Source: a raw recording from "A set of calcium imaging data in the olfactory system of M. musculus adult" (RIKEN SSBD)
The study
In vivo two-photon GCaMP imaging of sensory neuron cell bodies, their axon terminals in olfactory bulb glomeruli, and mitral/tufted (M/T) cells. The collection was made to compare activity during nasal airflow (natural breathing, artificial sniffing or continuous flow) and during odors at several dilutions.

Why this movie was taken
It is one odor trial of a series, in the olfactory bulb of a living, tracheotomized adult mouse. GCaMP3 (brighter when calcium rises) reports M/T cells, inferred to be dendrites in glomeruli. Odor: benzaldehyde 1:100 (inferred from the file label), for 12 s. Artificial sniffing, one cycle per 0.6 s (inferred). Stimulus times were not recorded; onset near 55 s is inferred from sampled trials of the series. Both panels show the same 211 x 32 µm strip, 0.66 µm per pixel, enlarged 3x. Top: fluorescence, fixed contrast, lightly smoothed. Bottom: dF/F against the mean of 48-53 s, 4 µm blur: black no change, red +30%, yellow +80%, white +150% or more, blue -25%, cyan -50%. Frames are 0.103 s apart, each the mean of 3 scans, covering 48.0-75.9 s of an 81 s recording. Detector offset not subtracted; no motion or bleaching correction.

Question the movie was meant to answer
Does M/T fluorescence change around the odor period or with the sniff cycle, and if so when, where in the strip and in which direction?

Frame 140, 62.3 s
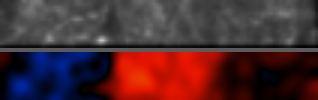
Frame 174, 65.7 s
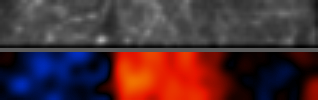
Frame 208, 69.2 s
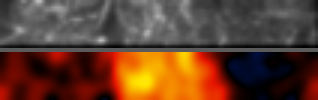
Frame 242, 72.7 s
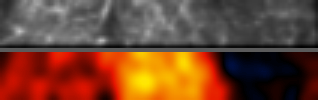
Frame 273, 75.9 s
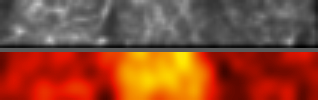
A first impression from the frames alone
The glomerulus gets stronger when odor ends and holds a flat, sniff-independent plateau for about 9 s. Seen: calcium climbs from a trough near +34% (66.5 s) to about +69% (67.5 s), then stays near +60-70% to the last frame without a clear 0.6 s rhythm, while the first territory follows every sniff. The notes say the rise repeats 12.0-12.1 s after the first response in three other trials. Known: GCaMP3 decays far faster than this, and the signal was rhythmic even near +80%, so indicator decay or saturation does not explain it. Inference: the drive after odor is tonic and differs in kind from the drive during odor. Candidates are odorant kept in mucus, prolonged receptor neuron firing, or persistent external tufted/mitral excitation. Another candidate is a product of benzaldehyde, which nasal mucus enzymes are known to oxidize or reduce, if this receptor prefers the product or if benzaldehyde itself partly blocks it until it clears.

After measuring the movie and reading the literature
Glomerulus brightens and loses most sniff rhythm
In four of four trials in one mouse bulb field, about twelve seconds after a benzaldehyde response began, when the odor should be ending, one glomerulus rose to a nearly steady calcium level and lost most of its sniff rhythm, while its neighbour still followed the sniffs.

What could not be tested comes first: there is no odor detector trace, no blank trial, no other dose or duration, no sensory terminal recording and no second animal. Cause and mechanism are therefore open, and everything below concerns one glomerulus seen in four trials.

During benzaldehyde the middle glomerulus answers with a peak and then with a calcium rise at every sniff. In 4 of 4 trials, 11.6-11.8 s after its own onset, when the odor should be ending, it does not relax. Its mean level climbs from 64-91% to 102-107% above baseline within about half a second. In 3 of 4 the new level lies above most late-odor peaks; in trial 16 the troughs merely fill. The sniff rhythm shrinks three- to five-fold in 4 of 4, but is not wholly lost: it fades over seconds, and trial 16 keeps a small one to the end. Sniffing has not stopped, because the left glomerulus, suppressed during odor, regains a strong rhythm.

The plateau is flat in two trials and sags in two. In trials 17 and 19 it drops in the last half second, as the right glomerulus revives, so it may be ending as the excerpt stops. The image does not shift. Calcium could fall by about 200% per second during odor, and large sniff oscillations rode on mean levels above the plateau in 3 of 4 trials, so decay and ceiling fail as explanations. Three-scan averaging preserves the rhythm elsewhere; averaging over the territory could still hide dendrites that follow sniffs out of phase.

A mostly tonic late signal is shown; a drive that 'differs in kind' is not. The same sustained excitation may be present during odor and be cut down on each cycle by inhibition or by high-dose suppression of sensory neurons. I favour release from such suppression at about 50%. Against it, the strongest visible neighbour was already near baseline and did not change at the step, and the left glomerulus began recovering before offset and lagged by 0.6 s in one trial. Odorant held in mucus could prolong the drive but does not alone predict a step up. The metabolite idea is untested. A delivery artefact remains possible.

The nearest paper opened reports glomerular glutamate that declines slowly after odor and tonic responses without breathing rhythm (PMC8059884). Offset responses are known in a few percent of glomerular regions and in some mitral cells. What is left as new is the step up combined with the loss of most sniff locking. The afterimage paper and the probable source paper could not be read, so even that may be in print.

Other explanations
Odorant or metabolite retained in mucus giving tonic receptor drive, without release (about 20%). For: lasts 8 s or more, little sniff locking. Against: retention alone predicts continuation or decay, not a step up; a metabolite would have to rise in about 0.5 s. Chemistry untested.
Delivery artefact: a second odor rise or leak near 67 s (about 15%). For: fixed 11.6-11.8 s interval in 4 of 4, no detector trace, no blank. Against: left's sniff rhythm grows at that time, so airflow is still pulsing; right does not respond again, though it may be refractory until about 75 s.
Intrinsic or external-tufted persistent excitation (about 10%). For: persistent mitral discharge is a published title. Against: needs an offset trigger.
Desynchronized sniff responses averaged away within the territory (part of any of the above; untested).
Decay, saturation, focus shift, light bleed from left (about 5% together); post-step regression of middle on left r = -0.38, -0.20, -0.09, 0.19, so trial 16 keeps a weak opposite-phase relation.

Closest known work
Nearest opened: PMC8059884 (passages), glutamate onto M/T tufts. Same: prolonged increases that return slowly after offset; many tonic responses without respiratory patterning. Differs: no step up at offset with a change from rhythmic to mostly tonic in the passages read; 2-4 s odors. That combination is what is left as new.
PMC3578271 (passages): OFF responses in 3% of juxtaglomerular cells and 2% of glomerular regions. Same: offset-timed glomerular calcium rise. Differs: cell OFF responses described as transient; here a glomerulus already excited during odor.
PMC4219419 (passages): mitral cells occasionally show off-responses, none in almost 1000 external tufted pairs. Differs: single cells, no loss of sniff locking in the passages read.
PMC6397952 (passages): M/T cells responding to concentration decrements on a one-sniff scale; not a many-second plateau.
PMC3610170 (passages): offset responses of M/T glomeruli can come from sniff bursts; here the rhythm stays near 1.67 Hz.
Patterson et al. 2013, PMC3761593 (odor 'afterimage'; could not be opened) and Matsumoto et al. 2009 (persistent mitral discharge; not opened, citation): by title the likeliest parents. Whether they already show this is unchecked.

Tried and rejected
Rejected: motion or focus, repeated frames, pixel or indicator ceiling, indicator decay, light bleed from left, stopped sniffing. Not run: block-by-block rhythm after the step; blank, dose and duration controls (not available). Benzaldehyde metabolite: a search found general papers on mucus enzymes, nothing that tests this glomerulus. PMC11908152, PMC5517565, PMC7335155 and PMC8275716 gave no match for the offset terms searched; PMC8127944 excludes offset dynamics from its analysis; PMC4672005 only cites the afterimage paper. Bottom colour-map decoding is approximate.

